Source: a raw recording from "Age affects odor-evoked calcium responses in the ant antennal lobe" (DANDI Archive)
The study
The authors image odour-evoked calcium signals in the antennal lobe of living clonal raider ants (Ooceraea biroi), to test whether odour coding differs between ants about two weeks old (nurse-like) and about two months old (forager-like). Ants received five general odorants or two alarm pheromones at 3% or 48% in paraffin oil, or the solvent.

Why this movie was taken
It is one of many recordings in that comparison, not chosen for what it shows. An 18-day-old worker gets 48% ethanol, a general odorant, triggered from 2.4 to 7.4 s. GCaMP6s (brighter when calcium rises) is in Orco-positive olfactory sensory axons in the glomeruli. Two-photon, right antennal lobe; up is lateral, right is anterior, though the picture may be rotated or mirrored. Top row: mean of 4 planes 25-70 µm deep; bottom: 4 planes 85-130 µm deep; glomeruli outside these are missed. Left: fluorescence, contrast set per row. Right: dF/F against the first 3 volumes (black -25%, dark grey no change, light grey +75%, white +250%). 40 volumes, 1.21 s apart, 0-47.18 s; 0.385 µm pixels. Aligned in x and y only: depth shifts can cause flicker or lobe-wide mottling, and bleaching slow dimming; neither is corrected.

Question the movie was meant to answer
Does calcium in the imaged glomeruli change around the ethanol stimulus, and if so where, when and in which direction?

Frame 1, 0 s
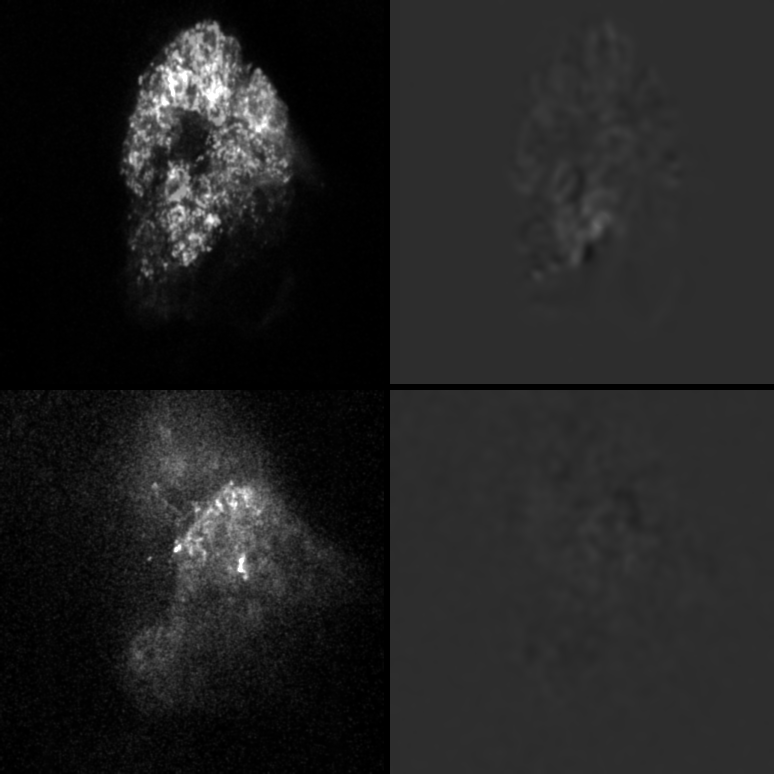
Olfactory sensory neurons in this ant's antenna send axons through the antennal nerve into the antennal lobe, where axons sharing a receptor generally converge on one glomerulus and synapse with projection and local neurons. Orco is the co-receptor that odorant receptors need to form working channels. When an odorant opens them, the neurons fire and calcium enters their terminals, so GCaMP6s here reports the input to the lobe rather than its output. Clonal raider ants have about 500 glomeruli, and earlier work found that single odours usually activate only a few. The experiment asks which of these axons, if any, respond to strong ethanol.

The valve has not yet opened and the terminals are at rest. Resting GCaMP6s already outlines densely packed, granular axon terminals in the shallow lobe, surrounding a dark core that probably holds few labelled axons, perhaps a tract or other neurites. The deeper planes are dimmer, with punctate axons along one edge. dF/F is nearly flat, as expected because this volume is part of its own baseline. The small adjoining light and dark patches toward the medial end of the shallow lobe look more like slight tissue movement than spontaneous activity, although the latter cannot be excluded.

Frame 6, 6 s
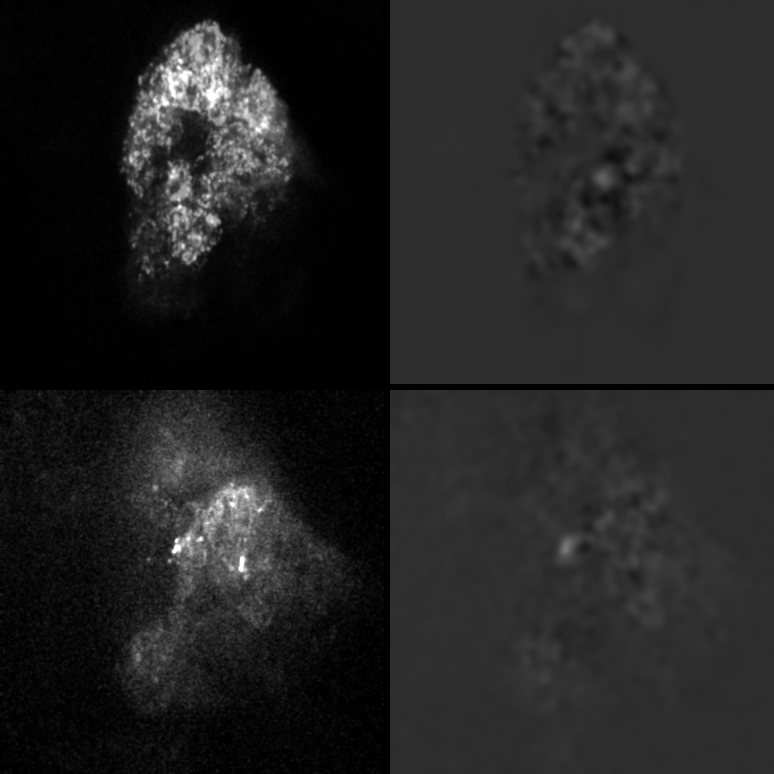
Ethanol has not produced a clear calcium response in the shallow Orco axons, although the valve was triggered about 3.6 s ago. Terminals near the medial end of the shallow lobe darken around valve opening, then lighten within one volume. Light and dark patches now sit side by side through the shallow lobe. A glomerulus receiving odour-driven spikes should instead brighten as a compact unit and stay bright over several volumes. In two other ants given the same ethanol, shallow glomeruli rose by about 70% and were clearly bright by 5-6 s, so slow delivery alone is a weak explanation here.

Two small spots are candidates, one medial to the dark core and one among the bright puncta at the posterior end of the deep arch. The deep spot jumps from near zero to about +35% within one volume, at a time that suits an odour response. However, the deep axons change pattern in that same volume, with puncta along the arch fading or appearing and its outline sharpening, so the tissue may have shifted in depth. Alternatively, this ant's ethanol-sensitive neurons may be few, outside these planes, or not Orco-positive.

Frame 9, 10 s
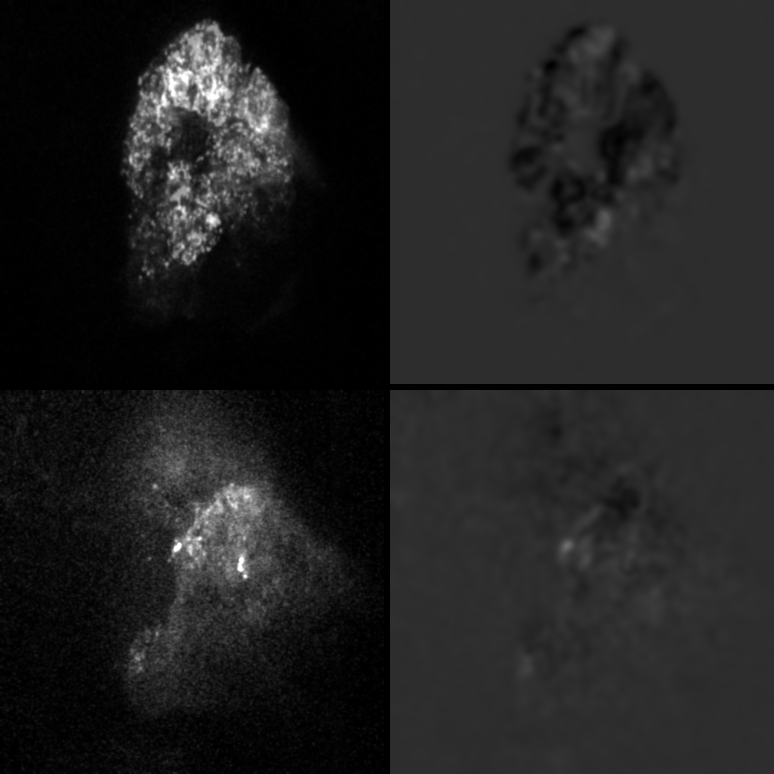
The medial axon terminals briefly looked like a response, but tissue movement explains them better than ethanol-driven calcium. By about 7 s, late in the stimulus, a medial cluster and patches running anteriorly from it lighten and hold for two volumes, but the cluster has a sharply dark spot at its edge. By 10 s, just over 2 s after the valve closed, most of this pattern has reversed within one volume. Dark patches cover much of the shallow lobe, and a different spot near its medial anterior edge is light.

Odour-evoked inhibition could lower terminal calcium, but should follow glomerular boundaries. Here the resting texture also changes, and a diffuse medial region of the deep planes resolves into puncta, so different axons have probably moved into focus. The shallow candidate near the dark core is lost in this shift, which weakens it. The deep one persists but overlies bright puncta sensitive to small displacements, so it remains unresolved.

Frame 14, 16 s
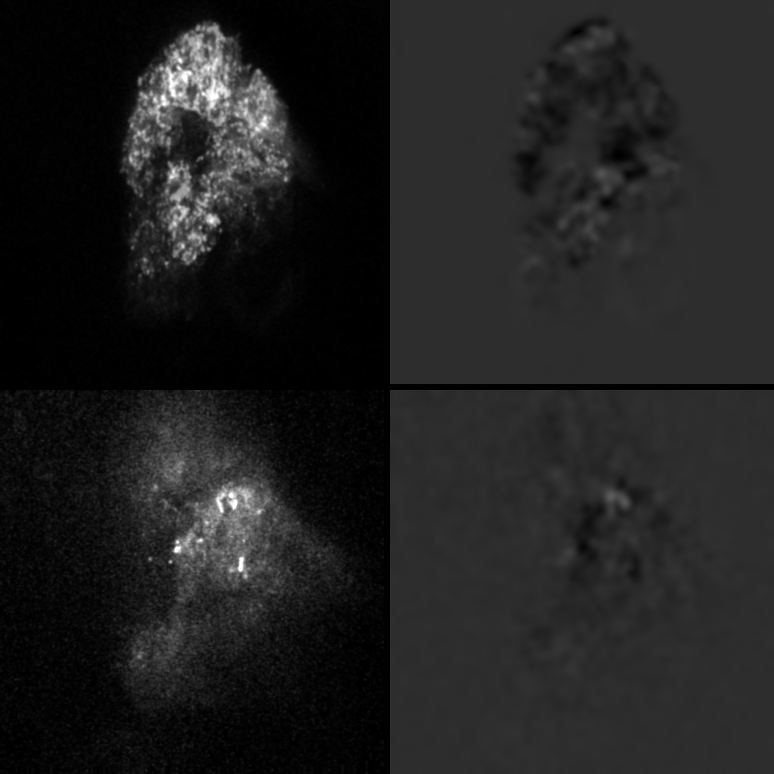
Movement of the brain remains the best explanation for most signal changes in these axons. After the valve closed, the shallow terminals alternate between two earlier patterns. At about 13 s a medial cluster lightens beside a dark spot, much as it did late in the stimulus. At 15 s the dark patches and light anterior-edge spot of 10 s return, and by 16 s they have largely gone again. Calcium-driven GCaMP6s signals are unlikely to switch and recur like this without another odour pulse. The deep axons as a whole swing in step with the shallow ones. Haemolymph pumping or muscle contraction may be shifting the lobe.

The deep candidate behaves differently: it stays near +30% to about 12 s through a full shallow swing, falls to about half that by 13-15 s and is nearly gone at 16 s. A small calcium transient therefore remains possible. However, at 16 s other axons, at the lateral apex of the arch, brighten abruptly more than 8 s after valve closure. Compact deep brightenings can thus occur without odour, from spontaneous firing or from axons coming into focus, so the candidate is not a secure ethanol response.

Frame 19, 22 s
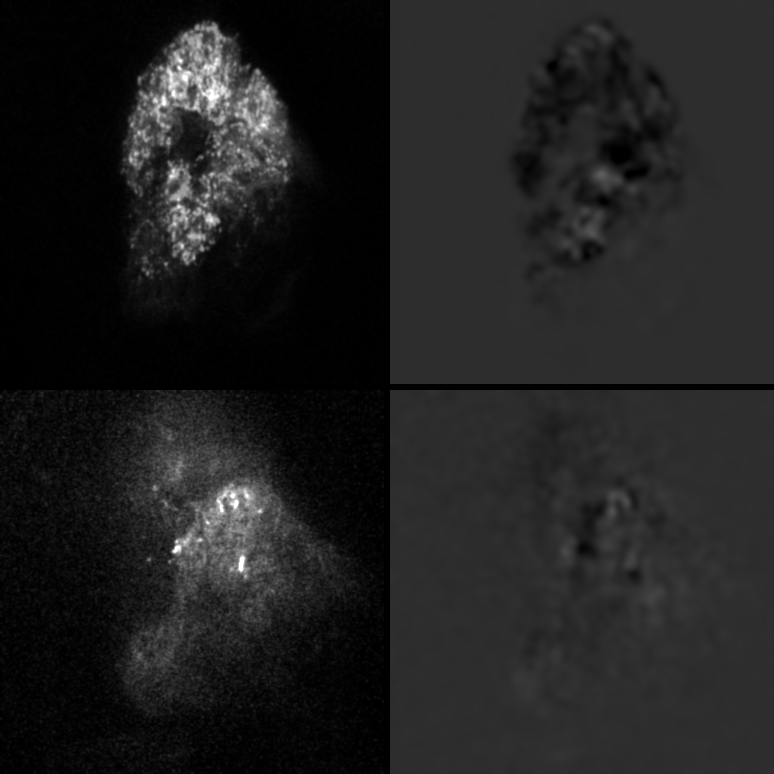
The terminals show no sign of a delayed ethanol response, but axons at the apex of the deep arch give the most calcium-like signal so far. The pair that brightened at 16 s peaks at 17 s, about 20-25% above baseline, then fades over several volumes without reversing when the shallow pattern flips. It began too late for ethanol. Spontaneous firing could produce this course, but the puncta also regroup into two bars with dark flanks, so a slow passage through focus is at least as likely.

The lobe meanwhile keeps shifting in depth. The shallow medial cluster lightens beside its dark spot at 17 s, gives way at 18-19 s to the dark patches and light anterior-edge spot, and is back by 21-22 s. These irregular swings suit body or haemolymph movement, though faster pumping could be undersampled at one volume per 1.2 s. The deep candidate at the arch's posterior end returns for one volume at 17 s, in step with the swing and without odour, which weakens it as an ethanol response.

A ring-like outline, probably terminals lining one glomerulus, also sharpens medially at 17 s. In honeybees, axons from some antennal sensilla branch mainly in the outer regions of glomeruli (PMC4148592). Dark shallow patches that now outlast each swing suggest slow depth drift or bleaching rather than inhibition.

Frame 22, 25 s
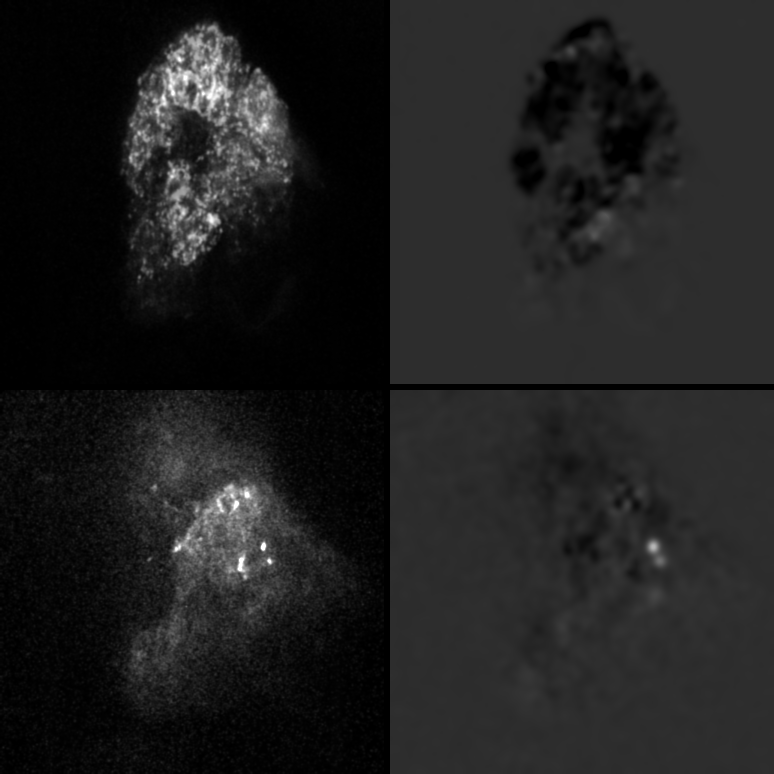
The deep axons show a new local brightening, but movement explains it better than late ethanol-driven calcium. Two compact puncta, anterior to the rod-like bright axon and medial to the arch, are faint at 23 s, one is clear by 24 s, and both are bright at 25 s, 18 s after valve closure. The stronger rises by about 70%, roughly twice the candidate seen around the pulse. Their rise begins before the shallow pattern flips, so spontaneous firing in a few terminals is possible. However, they emerge as sharp points where almost nothing was visible at 22 s, and the nearby rod also changes shape, so bright axons are probably drifting into focus. The ring-like glomerular outline medial to them reappears at 24 s and is lost again at 25 s, which also points to depth movement.

The shallow terminals hold the medial-cluster pattern to 24 s, then switch at 25 s to dark patches with a light anterior-edge spot. A compact posterior patch darkens again as they switch. It could be one glomerulus losing calcium, but it darkened in the same way with earlier swings at 15 and 18 s and its neighbours darken too, favouring movement over a new inhibition.

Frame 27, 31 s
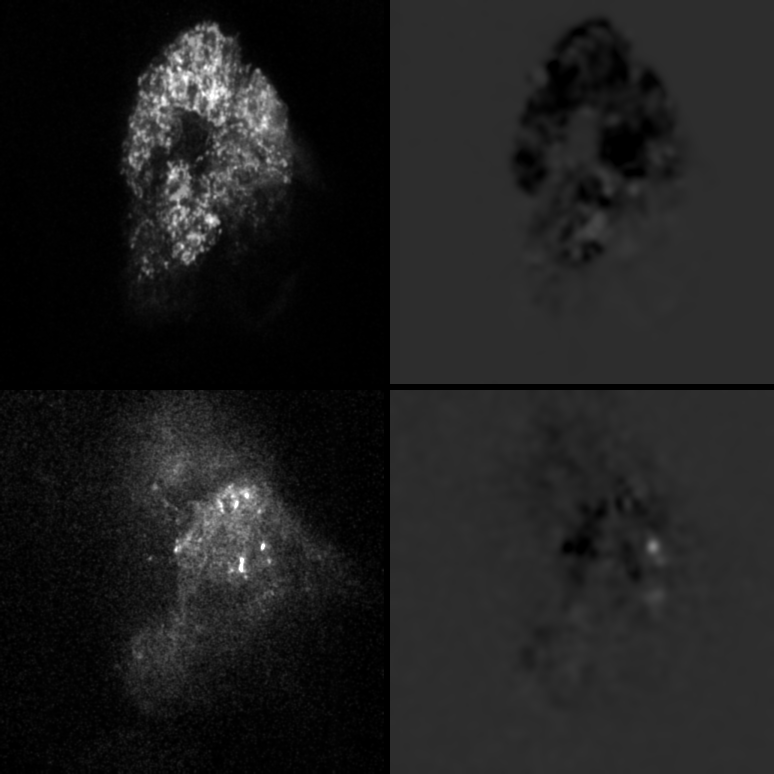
The shallow terminals still give no sign of ethanol-driven calcium; the lobe probably makes one more swing in depth. The light anterior-edge spot weakens into a mixed pattern at 27 s, the medial cluster lightens among sharply dark spots at 28-29 s, and the earlier pattern returns at 30-31 s. The compact posterior patch, which might have been one glomerulus losing calcium, shrinks and lightens at 28-29 s, then darkens again at 30 s. That reversal in step with its neighbours favours displacement over inhibition. The patch anterior to the dark core stays dark throughout, consistent with underlying drift or bleaching.

In the deep axons, one of the two new puncta remains bright but weaker than at 25 s, while its partner becomes faint. Slow GCaMP6s decay after spontaneous firing could do this. However, the nearby rod-like axon lengthens and a dark patch behind the arch comes and goes, so shifting focus remains likelier.

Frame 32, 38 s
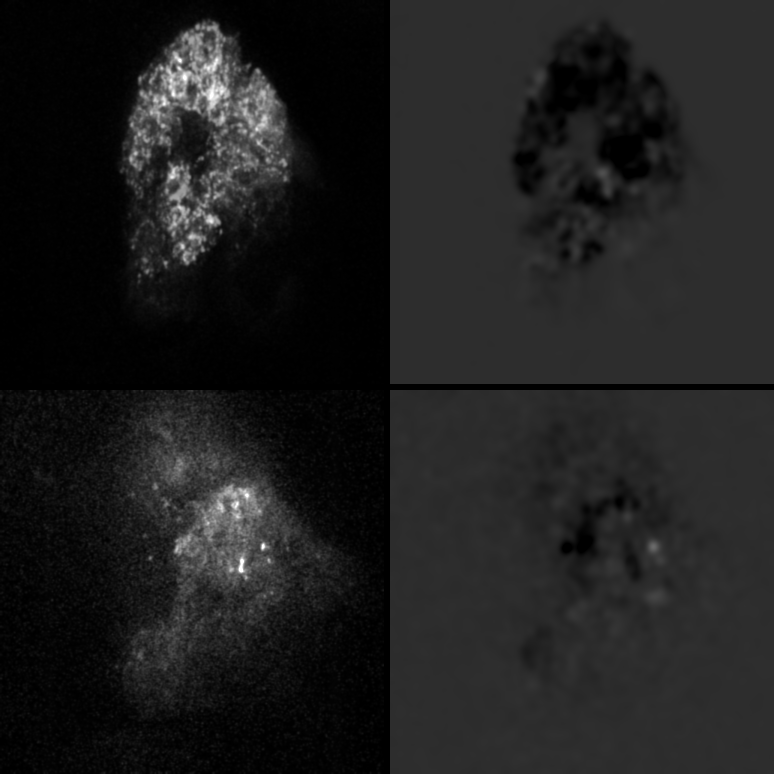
The shallow axon terminals go through another movement-like swing, with no sign of calcium driven by the ethanol pulse about 30 s earlier. The medial cluster lightens beside sharply dark spots at 33 s, holds to 35 s, then gives way within one volume to dark patches at 36 s. Only a mixed pattern has returned by 38 s. The 36 s state lacks a clear light anterior-edge spot, so the lobe probably moves around a drifting depth rather than switching between two fixed positions.

Dark patches have meanwhile deepened and spread through the lateral shallow lobe. Bleaching may contribute, but their patchiness and the changed resting texture favour drift over inhibition.

In the deep axons, the brighter of the two new puncta, anterior to the rod-like axon, persists at a reduced level about 14 s after it appeared. A single spontaneous calcium transient should mostly have decayed by now, which strengthens the case for an axon shifted into focus, although repeated firing could sustain it. Puncta along the arch also blur and darken by 38 s.

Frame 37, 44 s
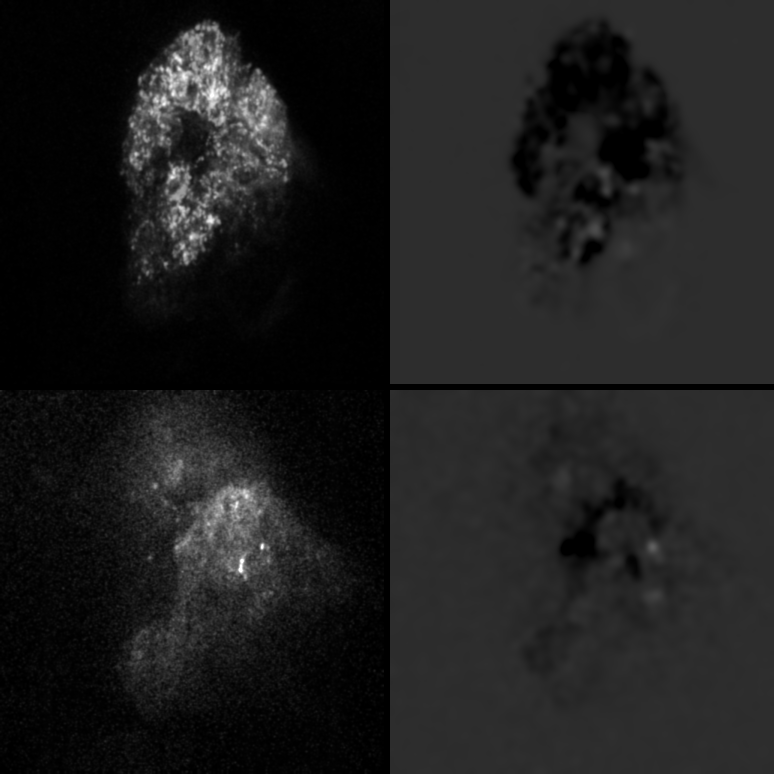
The axon terminals still show no calcium response that can be tied to ethanol, and the shallow and deep axons keep shifting together, now more visibly than before. The shallow medial cluster lightens beside sharply dark spots at 39-40 s, gives way to darker patches at 41-42 s, and returns at 44 s. In step with it, a faint light patch lateral to the deep arch appears, vanishes and begins to reappear, while the dark patch at the arch's posterior end, where the early candidate lay, grows, shrinks and grows again. One movement of the whole lobe explains this more simply than separate groups of sensory neurons firing in synchrony.

Beneath the swings, the large patch anterior to the dark core stays strongly dark and lateral darkening persists, consistent with depth drift plus some bleaching. By 44 s the puncta along the deep arch have blurred, as if leaving focus. The punctum anterior to the rod-like axon remains about 19 s after brightening, further favouring displacement over a single calcium transient.

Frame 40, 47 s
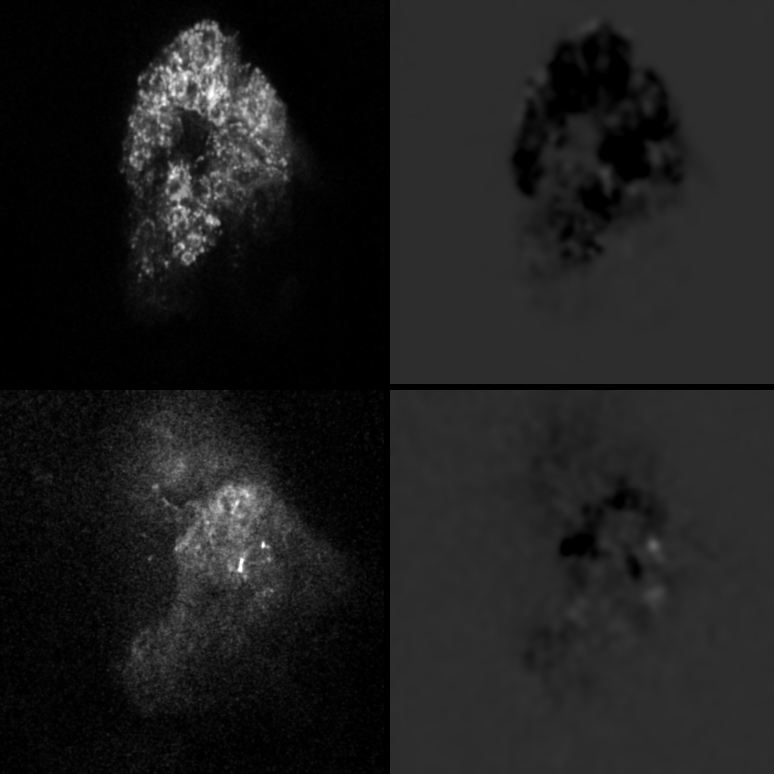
The whole lobe probably makes one last swing in depth, with no calcium change in the Orco axons that can be tied to ethanol. The shallow medial cluster lightens beside sharply dark spots at 45-46 s, then loses its light patches within one volume at 47 s. The deep patch lateral to the arch brightens and fades in step. Meanwhile, the punctum anterior to the rod-like axon nearly vanishes at 45-46 s and returns as a sharp point at 47 s, when puncta along the arch and a fine process lateral to it also sharpen. This makes an axon moving in and out of focus much likelier than repeated firing.

Strong darkening anterior to the dark core and laterally persists, probably from depth drift plus some bleaching. Across the recording, neither excitation nor inhibition by ethanol is secure. The small deep candidate during and just after the pulse remains unresolved, and weak responses or glomeruli outside these planes could have been missed.

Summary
Olfactory sensory neurons carry odour information from the antenna to glomeruli in the antennal lobe. GCaMP6s in their Orco-positive axons reports calcium in this input, not the lobe's output. At 0 s, resting terminals pack the shallow lobe around a dark core, while sparser bright axons form an arch in the deeper lobe. During the ethanol pulse (2.4-7.4 s), light and dark patches appear side by side, and a compact spot at the arch's posterior end brightens by about 25-40% from 6 to 12 s. It is nearly gone by 16 s but returns for one volume at 17 s. The shallow terminals alternate between recurring patterns every few seconds until 47 s, and the deep axons shift in step throughout, most visibly from 39 s. Axons at the arch's apex brighten at 16-17 s and fade over several volumes. Two deep puncta appear at 23-25 s, and one later nearly vanishes and returns. The shallow lobe dims by about 16% on average by 47 s, with strong dark patches. Movement of the lobe in depth, with slow drift and some bleaching, probably explains nearly all of this.

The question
The movie answers only partly. Fluorescence changes around the pulse, but no calcium change can be securely tied to ethanol. The best candidate for excitation is the deep spot at the arch's posterior end. Its timing suits a transient, and it persists through a shallow swing at 10 s. In another ethanol trial from this ant the same site also brightens during the pulse, by about 30-40%. Against this, the site brightens again there at 19-22 s without odour, just as it returns at 17 s here. Axons at the arch's apex and two puncta brighten comparably or more, 8-18 s after the valve closed. By 38-47 s the candidate site falls well below baseline. Shallow darkening at 10 s is unlikely to be inhibition, because it reverses and recurs without another pulse; its later spread fits drift and bleaching. In two other ants the same ethanol raised calcium-linked fluorescence in shallow glomeruli by about 70-115% from 5-6 s, staying clearly raised for several seconds after the pulse. No response of that kind is seen here, but weak responses or unsampled glomeruli remain possible.

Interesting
1. The lobe swings every few seconds, long after valve closure. Shallow and deep axons change together, so the whole lobe probably moves. Haemolymph pumping or muscle contraction could be the cause. I am fairly confident of movement, but not of its cause. Faster volumes with a calcium-independent second fluorophore, plus video of the body, would test this.

2. The axons at the arch's apex brighten at 16-17 s, then fade over several volumes without following the swings. Spontaneous firing without odour could do this, but the axons also change shape, as if drifting through focus. My confidence is low. A calcium-independent reference fluorophore and recordings without odour would separate the two.

3. A ring-like outline in the deep lobe, clear at 17 s and again at 24 s, suggests that sensory terminals line the rim of a glomerulus and leave its centre to other neurites. A similar ring lies at about the same place in other recordings from this ant. In honeybees, axons from some antennal sensilla branch mainly in the outer regions of glomeruli, while projection neurons fill whole glomeruli (PMC4148592). My confidence is moderate. High-resolution imaging of fixed brains, with GCaMP and synapsin antibodies plus projection-neuron fills, would test it.

